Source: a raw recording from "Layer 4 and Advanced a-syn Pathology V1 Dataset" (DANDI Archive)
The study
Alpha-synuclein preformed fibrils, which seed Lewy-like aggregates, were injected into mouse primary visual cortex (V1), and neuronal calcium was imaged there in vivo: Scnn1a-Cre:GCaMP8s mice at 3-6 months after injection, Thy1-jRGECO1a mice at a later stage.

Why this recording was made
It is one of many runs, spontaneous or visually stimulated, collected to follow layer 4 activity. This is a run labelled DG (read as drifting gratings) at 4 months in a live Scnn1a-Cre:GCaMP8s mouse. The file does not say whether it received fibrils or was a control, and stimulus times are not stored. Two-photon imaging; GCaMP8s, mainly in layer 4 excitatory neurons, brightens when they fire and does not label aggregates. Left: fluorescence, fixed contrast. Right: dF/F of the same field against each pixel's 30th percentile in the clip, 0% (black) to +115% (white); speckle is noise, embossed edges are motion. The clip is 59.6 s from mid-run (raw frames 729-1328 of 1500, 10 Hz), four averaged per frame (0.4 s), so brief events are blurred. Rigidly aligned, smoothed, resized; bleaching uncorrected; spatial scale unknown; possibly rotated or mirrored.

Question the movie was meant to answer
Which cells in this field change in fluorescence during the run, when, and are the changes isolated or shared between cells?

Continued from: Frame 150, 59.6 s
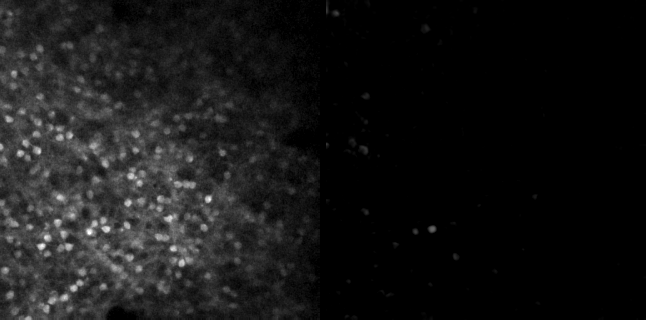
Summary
Layer 4 excitatory neurons receive thalamic input and amplify it through recurrent connections. In this field, small, changing sets of them were active over a weaker shared neuropil signal with a period close to 4.0 s. A scattered dozen or so somata were elevated at 0.0 s. Neuropil peaks came near 3.6, 5.6, 10, 13.6, 18.4, 22.0, 26.0, 29.6, 34.0, 38.0, 42.4, 46.0, 49.2, 53.6 and 58.8 s; their size varied and they were weaker late in the clip. Many neurons stayed elevated for seconds, longer than one GCaMP8s transient, so they probably spiked repeatedly. Adjacent cells near the thinning edge of the labelled population were active together from 15.6 to 18.4 s. A dense-side group brightened by 46.0 s and declined by 47.6 s, and a dense-side pair was strong by 56.8-58.0 s. The deepest lulls came at 32.4, 48.0 and 59.6 s. Silent somata kept nearly constant contrast through swells and lulls, so image brightness explains only a minor part of them.

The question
The movie answers much of it. It clearly shows which neurons change and roughly when: a mid-field soma from 20.8 to 31 s, a cell with radiating processes at 47.6 s, and the far sparse-margin cell at 18.4 and 28.4-30.4 s. Changes are both isolated and shared. Selective activity is clearest at 30.4 and 47.6 s, over low neuropil. Local sharing shows at 18.4 and 46.0 s. Wider sharing is the neuropil rhythm, which spans the whole field, the sparse corner included. Its regularity, and the same period in three other runs labelled gratings but not in a spontaneous run of this mouse, suggest that gratings pace it; a fourth gratings run shows it only weakly. The onsets of strong single-cell bursts show no such locking as a group. Without stimulus times, running or treatment, neither tuning nor a synuclein effect can be assigned.

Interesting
1. Adjacent neurons can be active together, as near the thinning edge at 18.4 s and in the dense-side pair at 56.8-58.0 s, while membership shifts over time. This could mean common input or recurrent coupling. Confidence is moderate for co-activity and low for coupling. Neuropil-corrected traces, shuffled correlations by distance and paired recordings would test it.

2. Some somata outlast falling neuropil, such as the mid-field soma at 30.4 s and dense-side somata at 50.4 s. Private input or persistent local excitation could sustain them. Confidence is fairly high for the persistence and low for its cause. Spike inference at 10 Hz, tuning from stimulus times and targeted electrophysiology would help.

3. The shared neuropil keeps a period near 4.0 s while strong somatic bursts do not follow it. In other work, V1 neuropil responds to gratings more reliably than nearby somata (layer 2/3; PMC5519560), and layer 4 neuropil and somatic signals can change in opposite directions (PMC6971207). Confidence is high for the rhythm and moderate for grating drive. Stimulus timestamps, pupil and running records, a static structural marker for focus, and matched fibril and control mice would test this and any pathology effect.

